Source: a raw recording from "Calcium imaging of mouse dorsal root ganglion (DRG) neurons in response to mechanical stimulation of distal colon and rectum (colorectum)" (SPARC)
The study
The authors remove mouse colorectum with its spinal nerves and T12 to S1 DRGs still attached, keep them in 32–34°C Krebs solution, and record DRG neurons while the colorectum is distended, sheared by fluid flow or exposed to chemicals. The aim is to characterise colorectal afferents and where they lie among the ganglia.

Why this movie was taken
It is one of many routine recordings, not selected for its content. It shows the L2 DRG of a female mouse, 20.1 weeks, zymosan group (treatment not detailed). VGLUT2 sensory neurons express GCaMP6f (brighter when calcium rises); only a small share serve the colon. The stimulus, inferred from the file name, is mucosal shear (20–30 ml/min in the record); onset times are unknown. Top: widefield fluorescence, reduced in size. Bottom: the same field, aligned, showing local rise over baseline relative to surroundings (black none, white 4%), lightly smoothed in space and time; it hides field-wide changes, and focus shifts, movement or debris can light it up. Rings or crescents during tissue shifts are probably dust. The 168 frames are one in 11 of 1839, so brief events may be missed. No time stamps (complete recordings in this series last about 30–35 s); scale unknown.

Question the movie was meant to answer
Do any neurons in this ganglion change calcium during colorectal mucosal shear, and if so where and when?

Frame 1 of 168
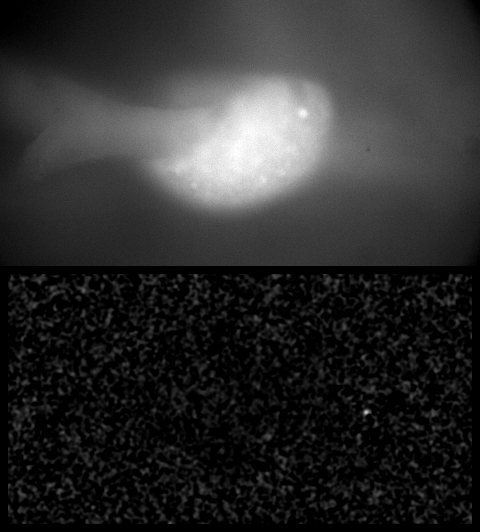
The L2 dorsal root ganglion holds the cell bodies of sensory neurons, each sending one axon branch out to the body and another to the spinal cord. Here it is the bright oval, continuous with a dimmer, forked nerve or root trunk on one side and a fainter band on the other. Its VGLUT2 neurons, largely excitatory glutamatergic afferents, carry GCaMP6f, so the packed somata outshine the axon tracts.

In colorectal afferents generally, mechanically gated channels in the endings depolarise the terminal. Spikes then travel to the ganglion, where voltage-gated calcium channels let calcium into the soma. The experiment asks whether fluid shear across the mucosa drives any L2 neurons this way. Few, if any, should respond, because most cells here serve other targets, and zymosan might alter their sensitivity.

For now the ganglion is nearly quiet. One faint, roughly soma-sized patch, about 1% above baseline, stands out from the flicker close to a weakly bright cell near the lower margin. It could be a small calcium elevation already under way, but one frame cannot tell. One soma near the rounded end is conspicuously bright, with several weaker ones along the opposite margin, but they show no matching rise. Their brightness probably reflects high indicator expression, shallow position or steadily raised calcium. The sharpest local signal lies outside the ganglion beside a dark speck, so it is probably debris rather than a neuron.

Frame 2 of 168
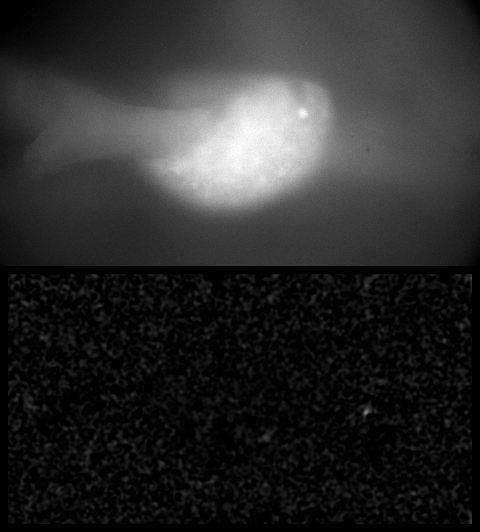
The L2 neurons still show no convincing new calcium response. The faint, roughly soma-sized patch near one of the weakly bright cells at the lower margin is weaker than in the opening frame, though it still stands above the flicker elsewhere in the ganglion. A fading signal would fit the tail of a small calcium rise that began before the recording did, with pumps and mitochondria clearing the load. At under 1% it could also be a slow settling of focus or lamp output as imaging starts. A neuron that began firing now should instead build a compact rise centred on its soma over the next frames.

The conspicuously bright soma at the rounded end stays steady with no rise of its own, consistent with high resting fluorescence rather than a new burst of spikes. The signal outside the ganglion persists beside the same dark speck, which supports debris. Since shear onset is unknown, this may simply be pre-stimulus baseline.

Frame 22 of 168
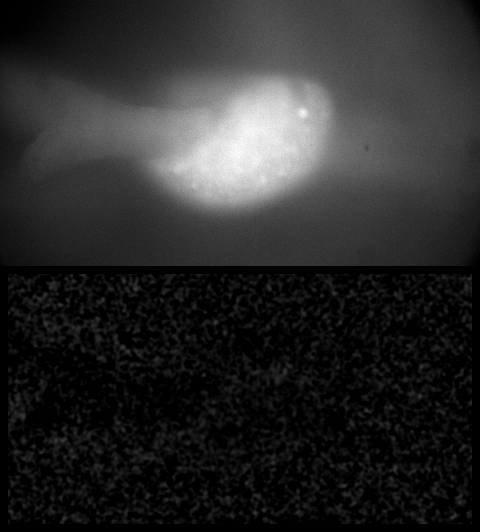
The L2 neurons remain without a new calcium response. The faint patch by the weakly bright cell at the lower margin fades gradually and reaches flicker level by about frame 18, roughly three to four seconds if the recording has the usual length. That decline would fit a small calcium load being cleared from activity before the recording began, but at under 1% a slow focus change remains possible. Another faint haze now lies deeper in the ganglion, between its centre and the conspicuous soma. It stays below about 1%, too weak to assign to a cell, and that soma itself shows no rise.

What is new at the end is a dimming of the whole field. The ganglion loses about 2% while the nerve or root trunk and the surrounding tissue lose about 4 to 5%, and the trunk shows up as a dark, trunk-shaped band where local contrast changes most. A loss shared by axons, somata and empty background fits a change in lighting, a passing shadow or scattered light rather than axonal calcium. The dark speck has moved slightly while its signal vanished, strengthening the debris reading.

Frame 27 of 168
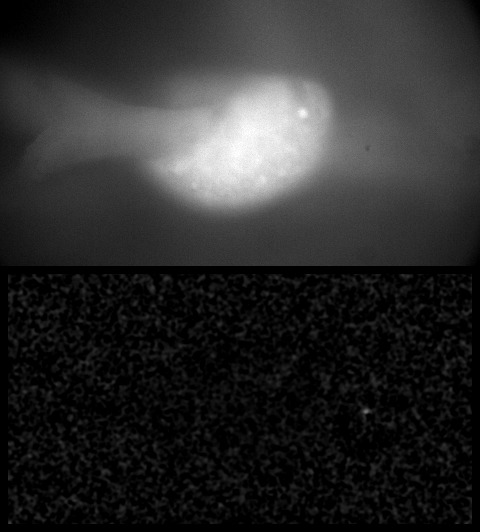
The L2 neurons remain quiet, and the field-wide dimming has reversed. The ganglion, the nerve or root trunk and the surrounding tissue reach their dimmest together around frames 23 to 25 and are all back near their starting level by now, within about a second if this recording has the usual length. The faint haze deep in the ganglion does not follow that course. It flickers at well under 1% and never condenses into a growing soma.

A fall and recovery shared by the whole field points to lighting or scattered light, perhaps someone or something moving near the preparation. Calcium is a poor explanation, because spiking would raise GCaMP6f fluorescence in active axons, not lower it across tissue and background alike.

The conspicuous soma and the lower-margin cells show no compact rise. The only distinct signal has returned beside the dark speck outside the ganglion, again fitting debris movement. No shear response is evident so far.

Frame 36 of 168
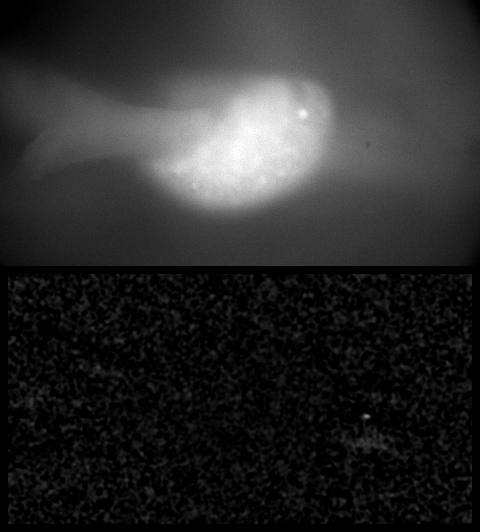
The L2 neurons still show no convincing calcium response, but the preparation has begun to shake. From about frame 29 the nerve or root trunk swings back and forth across its long axis, after holding still since the start, and the ganglion begins to shift slightly as well. As the dark speck beyond the rounded end moves back and forth, the small signal beside it moves to the opposite flank, as expected when debris uncovers brighter tissue.

A diffuse haze has also appeared along the lower edge of the faint band behind the speck. It appears, vanishes and returns stronger as the speck shifts, while a weak streak emerges along the upper margin of the trunk. Signals confined to tract borders fit this sideways movement better than axonal calcium, which should brighten the tract interior. Inside the ganglion, the earlier deep haze surfaces briefly and fades as the tissue changes position, and no soma holds a compact rise.

Shaking that starts abruptly and then repeats suggests an applied mechanical drive. This ganglion shakes similarly in its other shear recording and much less in its distension recordings, so pulsing from the flow pump or tubing is a reasonable guess, but nothing here records the flow.

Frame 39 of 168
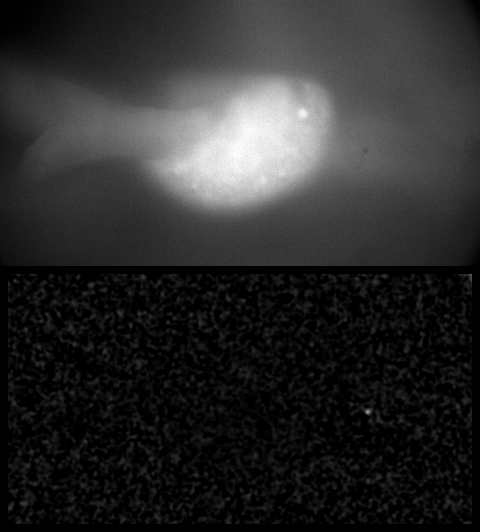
The L2 neurons remain quiet while the shaking carries on. The diffuse haze along the lower edge of the faint band weakens and then disappears as the dark speck slides back toward that edge, and the streak on the upper margin of the nerve or root trunk fades with it. The small signal beside the speck switches flanks again, as expected if moving debris uncovers the brighter tissue it had been hiding.

The ganglion shares the movement, swinging a small fraction of a soma's width around frames 37 and 38 and returning, while the trunk and speck travel further. The tracts therefore seem to be pulled or flexed and to drag the ganglion slightly with them. The fading of both border signals during this movement argues against axonal calcium.

No soma holds a compact rise, and shifts this small would not hide one, so there is still no sign of a shear response.

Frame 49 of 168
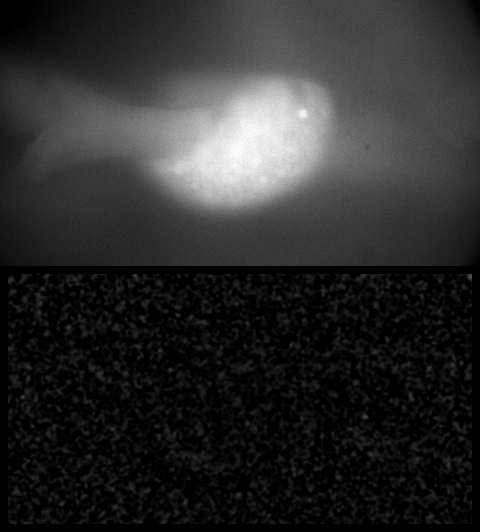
The L2 neurons still give no convincing calcium response, although a weak, broad haze now lies along the ganglion's lower margin, toward the nerve or root trunk. It spreads across several cell widths rather than centring on one soma, and the weakly bright cell nearby does not clearly brighten. It barely exceeds the flicker and is evident only at the end of the interval. A slight displacement or refocusing of the ganglion edge is the likelier cause, though weak calcium entry into out-of-focus cells cannot be excluded until we see whether it persists.

The mechanical disturbance outside the ganglion continues. The dark speck keeps moving back and forth, and its small signal follows the position it vacates, while haze along the lower edge of the faint band returns briefly, disappears and leaves only a trace now. This recurrence supports repeated motion rather than sustained axonal firing. The conspicuous soma shows no rise, so nothing yet marks a shear response.

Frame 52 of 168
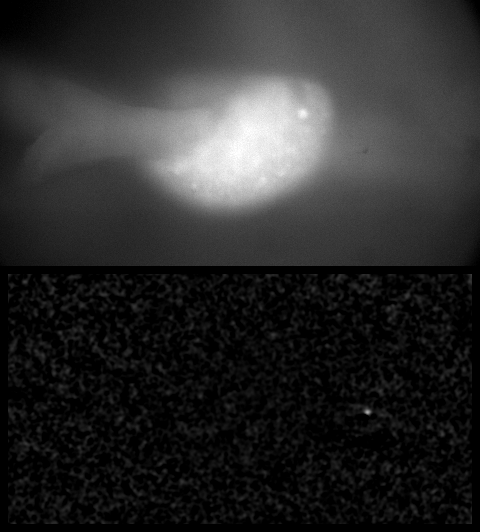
The L2 neurons remain without a convincing calcium response. The broad haze along the ganglion's lower margin lasted briefly, then sank to flicker level without centring on a soma. In DRG somata of this kind of preparation GCaMP6f usually takes one to two seconds to return to baseline [PMC6513768], so a strongly firing cell body should have stayed raised for longer and kept its place. The ganglion meanwhile makes its largest swing so far, around frame 51, still only a small fraction of a soma's width, and focus stays steady. Displacement of the ganglion edge therefore explains the haze better than calcium entry into deeper cells, though a weak out-of-focus transient cannot be excluded.

Outside the ganglion, the dark speck shifts again, toward the ganglion and the lower edge of the faint band. The small signal beside it strengthens at the spot it has just left, so it is uncovered background, not a neuron. The shaking continues, but no neuron has yet responded.

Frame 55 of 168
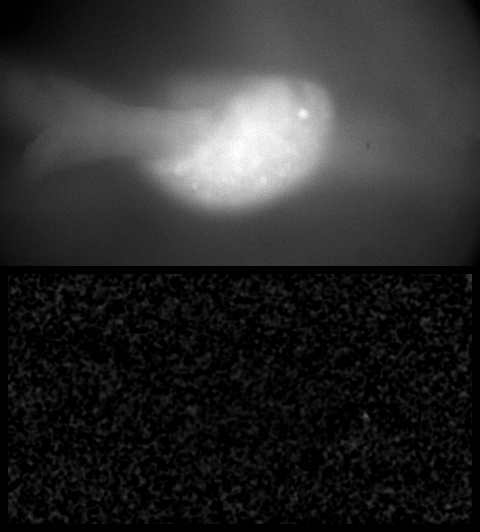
The L2 neurons remain quiet, with no soma in the ganglion rising above the flicker. The conspicuous soma holds steady, and the haze along the lower margin has not returned. Spiking strong enough to load a cell body with calcium would probably leave GCaMP6f raised across several of these frames, so the absence argues against a sustained response here, though not against a few isolated spikes or activity in deep cells.

Movement outside the ganglion has reversed again. The dark speck slides away from the lower edge of the faint band, and the signal beside it fades, then reappears weakly on the opposite flank, where the speck had been. A trace of haze returns along that lower edge at the same time, repeating the earlier pairing with the speck's position. This supports a band that flexes slightly back and forth, rather than axons firing, but its driver remains unknown. There is still no sign of a shear response.

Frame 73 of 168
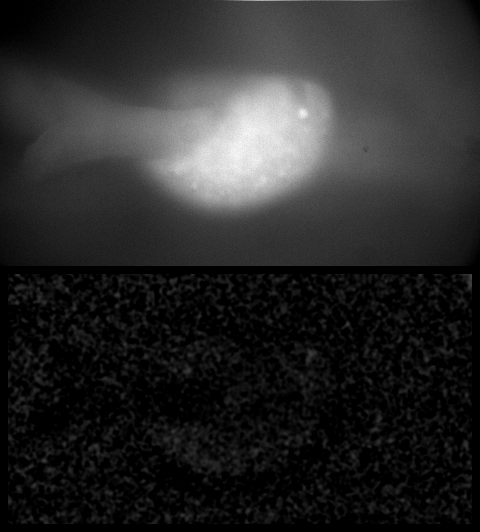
The L2 neurons stay quiet throughout this interval, although the mechanical drive on the tissue changes. The ganglion's own slow swings die away after about frame 60, while the nerve or root trunk goes on shaking and its frame-to-frame jumps grow. With one frame kept in eleven the true rate cannot be read, so a faster pulse is only one possibility.

The last frame brings an abrupt dimming of the whole field. The ganglion drops by about 4%, the trunk by about 7% and the background by up to about 11%, with no comparable jump in the ganglion's position and no loss of sharpness. The weak haze spread over the lower margin, the upper flank and the rounded end therefore arises mostly because the ganglion dims proportionally less than its surroundings, so its borders appear to brighten. Calcium entering several groups of cells at once would raise their fluorescence, which is not what happens.

The conspicuous soma keeps its contrast and shows no rise. A disturbance this sudden could come from the rig or from someone moving near it. A weak calcium rise could still hide beneath the haze, so a signal persisting on an individual soma is what matters next.

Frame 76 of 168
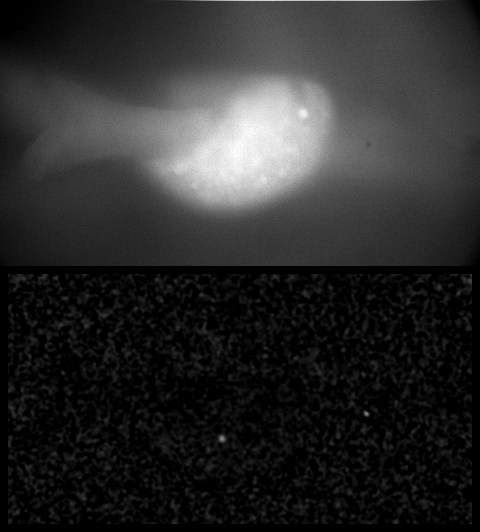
One L2 neuron has probably begun a calcium response, the first convincing candidate in this recording. A compact, soma-sized GCaMP6f rise appears in frame 74, directly after the abrupt field-wide dimming, in the lower half of the ganglion and inward from the weakly bright marginal cells. Within about half a second, if the recording has the usual length, it has strengthened in place to between 2 and 3% relative to surrounding tissue. Such a climb would fit a train of spikes opening voltage-gated calcium channels faster than the soma clears calcium. The cell hardly stood out from its neighbours in the plain fluorescence before, so it probably rests dim or lies slightly deep.

The haze along the lower margin fades as overall brightness largely recovers, while this spot keeps growing, so the spot has a separate, local cause. The signal outside the ganglion appears where the dark speck has just been, again marking debris.

The neuron starts roughly nine seconds after the tissue began to shake. If the shaking marks flow, this is a late recruitment, perhaps as the drive strengthens, but shear cannot yet be separated from spontaneous firing or a jolt at the moment of dimming. The conspicuous soma stays unresponsive.

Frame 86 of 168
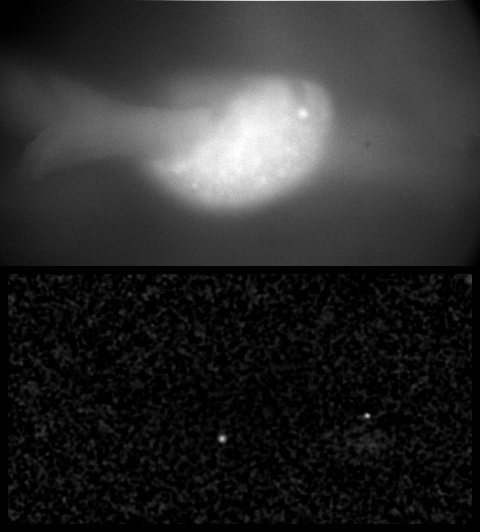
The active L2 neuron is holding its calcium raised, which makes a real response much more likely. Its compact GCaMP6f signal climbs quickly to about 3% relative to surrounding tissue, then stays on a shelf of roughly 3 to 3.7% until the end of the interval, about two seconds in all if the recording has the usual length. Out-of-focus glow from other cells probably dilutes this, so the rise within the soma may be larger. A few isolated spikes should have faded over that time, because GCaMP6f in DRG somata usually recovers within one to two seconds [PMC6513768]. A steady shelf instead suggests repeated firing, with calcium entry roughly matched by pumps and mitochondria.

Movement does not explain the spot. The ganglion slides sideways by a small fraction of a soma's width and comes back, the field as a whole brightens slightly, and the trunk and dark speck keep shaking, yet this soma keeps its signal throughout. No other cell joins it, and the conspicuous soma remains unresponsive. One active cell would fit the sparse colonic innervation expected here, but without flow timing, shear remains only a plausible cause.

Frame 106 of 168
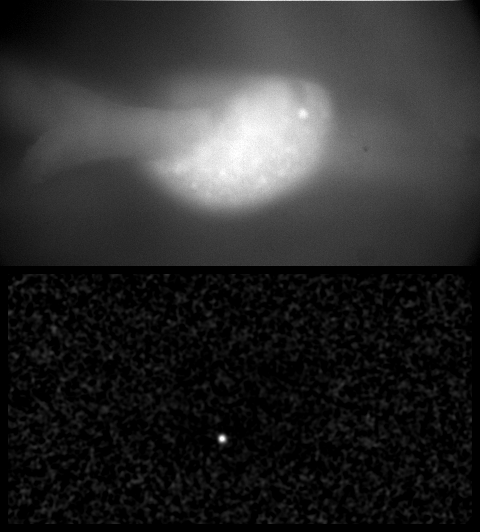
The active L2 neuron has pushed its calcium up in a second step and is holding it there, which makes this a sustained response rather than a brief transient. Its GCaMP6f signal leaves the earlier shelf, passes the 4% display ceiling early in the interval and levels off at about 6% relative to surrounding tissue for the last two seconds or so, if the recording has the usual length. The soma now also stands out as a small bright spot in the plain fluorescence, where it was indistinct before, confirming that a real cell brightened in place.

Stepwise loading followed by a plateau suggests that firing sped up and then steadied, with calcium entry again balanced by removal. A slowly adapting afferent under continuing shear could behave this way, but so could a spontaneously active neuron, and release from internal stores may add to it.

Movement still does not explain the response. The nerve or root trunk shakes more strongly in this interval than at any time before, but the ganglion itself hardly shifts. The strong drive coinciding with the second step is compatible with mechanical recruitment, though the timing alone proves nothing. No other neuron joins it, and the conspicuous soma shows no rise.

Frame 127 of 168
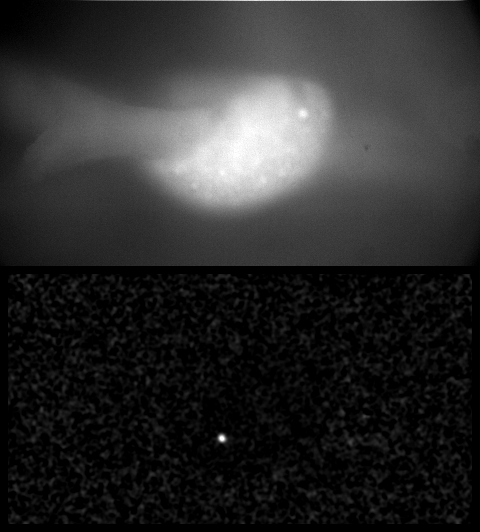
The active L2 neuron is keeping its calcium high, with one brief sag. Its GCaMP6f signal slips from about 6% to 5% relative to surrounding tissue around frames 109 to 111, then returns and holds near 6%, bringing the response to about ten seconds if the recording has the usual length. Other somata do not dip with it, so a short slowing of firing is likely. In DRG somata GCaMP6f usually fades within one to two seconds after spikes [PMC6513768], so this plateau needs continuing calcium entry, with repeated firing roughly matched by pumps and mitochondrial uptake. Slow clearance from a heavily loaded soma could help sustain it.

The persistence fits a slowly adapting afferent whose stimulus is still on. Classical colonic mucosal afferents usually give only a brief burst to light stroking and are rare in the splanchnic pathway [PMC6288476], so a long shear response here would be unusual, and a spontaneously firing cell remains possible. A decline soon after flow stopped would favour shear.

The nerve or root trunk shakes through most of the interval and begins to settle near its end, with weak haze coming and going at its edges, while the ganglion and this soma stay in place. No second neuron has joined it, and the conspicuous soma still shows no rise.

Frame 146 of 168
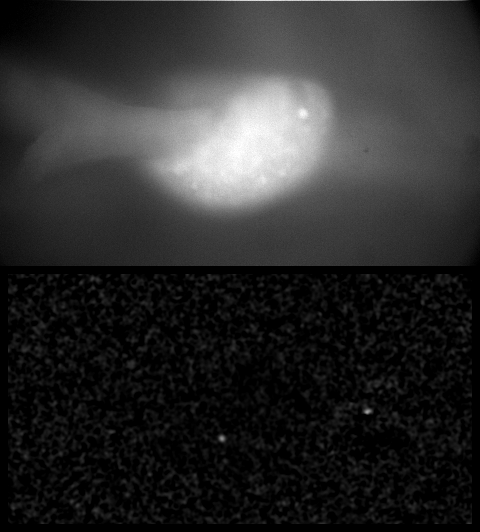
The active L2 neuron has begun to recover, clearing calcium faster than it enters. Its GCaMP6f signal stays near 6% relative to surrounding tissue for about the first second, falls to around 4% by frame 137, lingers there for just over a second, then drops below 3%, if the recording has the usual length. The soma's spot has also nearly vanished from the plain fluorescence.

Firing has probably slowed in stages, leaving pumps, exchangers and mitochondria to lower calcium in a soma loaded for about eleven to twelve seconds. A single cessation followed by slow clearance would give a smoother fall. A slight field-wide dimming accompanies part of the decline, but the signal is measured against its own surroundings and other somata keep their contrast, so lighting or focus explains little of it.

The shaking of the nerve or root trunk dies down just before this, settling around frames 125 to 131, and the neuron starts to fall about a second later. If the shaking marks flow, this is the order expected of a shear-driven afferent losing its stimulus. Adaptation or the end of a spontaneous burst would also fit, because the flow itself is not recorded. No other neuron has joined in.

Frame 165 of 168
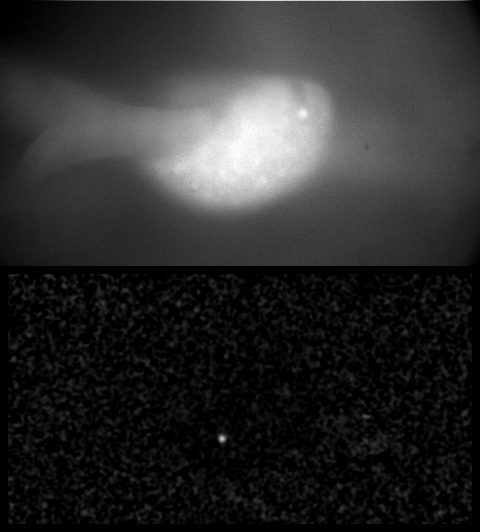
The active L2 neuron first lets its calcium fall further, then starts a second rise, so the recovery was a pause rather than the end of its activity. Its GCaMP6f signal drops to about 1% relative to surrounding tissue by frames 152 to 154, just above baseline. A small bump to about 2% follows, lasting under a second, and from frame 160 it climbs in the same place to about 4% in roughly a second, if the recording has the usual length.

Renewed firing, with calcium entry again outpacing removal, is the likeliest cause, and the bump looks like a short, weaker bout before it. The trough is real rather than a focus loss, because other somata keep their contrast through it and the ganglion does not shift. The signal beside the dark speck follows the speck's own movement.

The nerve or root trunk shakes only weakly as calcium falls and is as still during the second rise as at the start of the recording. If that shaking marks flow, the neuron is now firing without it, so spontaneous bursting, an after-discharge or an off-response becomes more likely for this second bout. The conspicuous soma and other neurons show no rise.

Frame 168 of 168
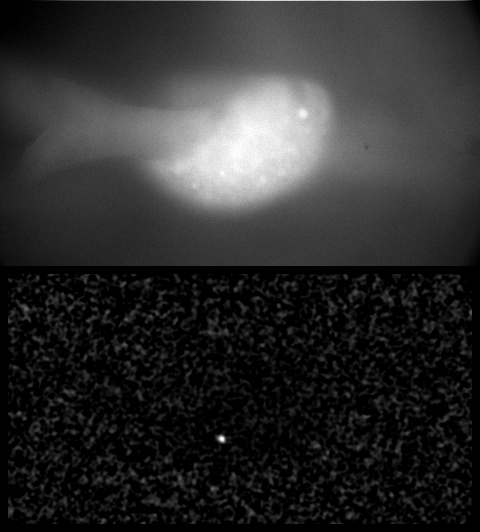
The active L2 neuron is still loading calcium as the recording ends, so its second response is cut off while rising. Its compact GCaMP6f signal climbs in place from about 4% to nearly 6% relative to surrounding tissue within roughly half a second, if the recording has the usual length, and the soma stands out again as a small spot in the plain fluorescence. Flicker increases across the whole field in the last frame, probably because smoothing has fewer frames to average there, but the rise is present without that smoothing.

Renewed firing remains the likeliest cause. The soma regains nearly its earlier level quickly, so the preceding fall probably reflected a drop in spiking rather than damage or indicator bleaching. The nerve or root trunk stays still meanwhile, so no visible mechanical drive accompanies this bout.

The recording therefore shows one convincing responder, in the lower half of the ganglion, active twice, with its first response starting at about frame 74. The conspicuous soma and other visible neurons never joined it. Without flow timing or a repeat trial, shear is plausible for the first response, but spontaneous bursting cannot be excluded for either.

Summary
The L2 ganglion houses sensory neuron somata whose GCaMP6f brightens when spikes open voltage-gated calcium channels. Times assume a 30–35 s recording. For about the first 14 s (frames 1–73) no soma began a convincing rise. One faint patch, about 1%, faded over the first three to four seconds. From about frame 29 the nerve or root trunk shook repeatedly, most strongly around frames 89–101, and settled around frames 125–131. Border hazes and the signal beside the dark speck follow this movement or two field-wide dimmings (frames 21–26 and 73).

At frame 74 (about 13–15 s) one dim neuron in the ganglion's lower half began loading calcium. Its signal rose to a shelf near 3%, stepped up to about 6% by frame 96, and held there with one short sag until about frame 133, probably because repeated firing kept calcium entry matched to removal. It fell in stages to about 1% by frames 152–154, bumped briefly, then climbed from frame 160 to nearly 6% at frame 168. No other neuron visibly joined, including the conspicuously bright soma.

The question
Partly answered. One L2 neuron clearly changes calcium. Its signal is at baseline through frame 73, is visible by frame 76, and is strong at frame 106, where the soma also stands out in the plain fluorescence. It falls through frame 146 and returns by frames 165–168. Its fixed position, and the flat contrast of neighbouring somata, make a real response very likely.

The movie does not show that shear caused it. Flow is not recorded. The shaking may mark it, since this ganglion's other shear recording shakes similarly and its two distension recordings much less. The first response starts about nine seconds after the shaking begins and declines about a second after it settles, which suits shear. The second rise comes with the tissue still, which does not. The cell is silent in a distension recording of the same ganglion and layer, as a mucosal afferent would be [PMC6513768], but also as a non-colonic cell would be. Weak, brief, deep or ganglion-wide responses could have been missed, so one responder is a minimum.

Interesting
1. The neuron loads in two steps and holds a plateau of about seven seconds. Colonic mucosal afferents usually give a brief burst to stroking and are rare in the splanchnic pathway [PMC6288476], so this could be slowly adapting firing to continuous flow, zymosan sensitisation, store release or an unrelated active cell. The plateau is certain, its cause is not. Simultaneous axon recording, then store depletion, would separate these.

2. The same neuron nearly recovers, then reloads within about two seconds while the trunk is still. Bursting, after-discharge or an off-response could do this. The trough and rebound are both well supported, because neighbouring somata stay flat. Logged flow, repeated trials and long no-flow recordings would test it.

3. Another soma close by responds in this ganglion's distension recording at the same layer, and one at the same place in its other shear recording, yet that place stays quiet here. If these are one cell, shear recruits it unreliably, or focus hides it. Repeated shear and distension at a fixed focus, with retrograde tracing from the colon, would show which of these cells are colonic.

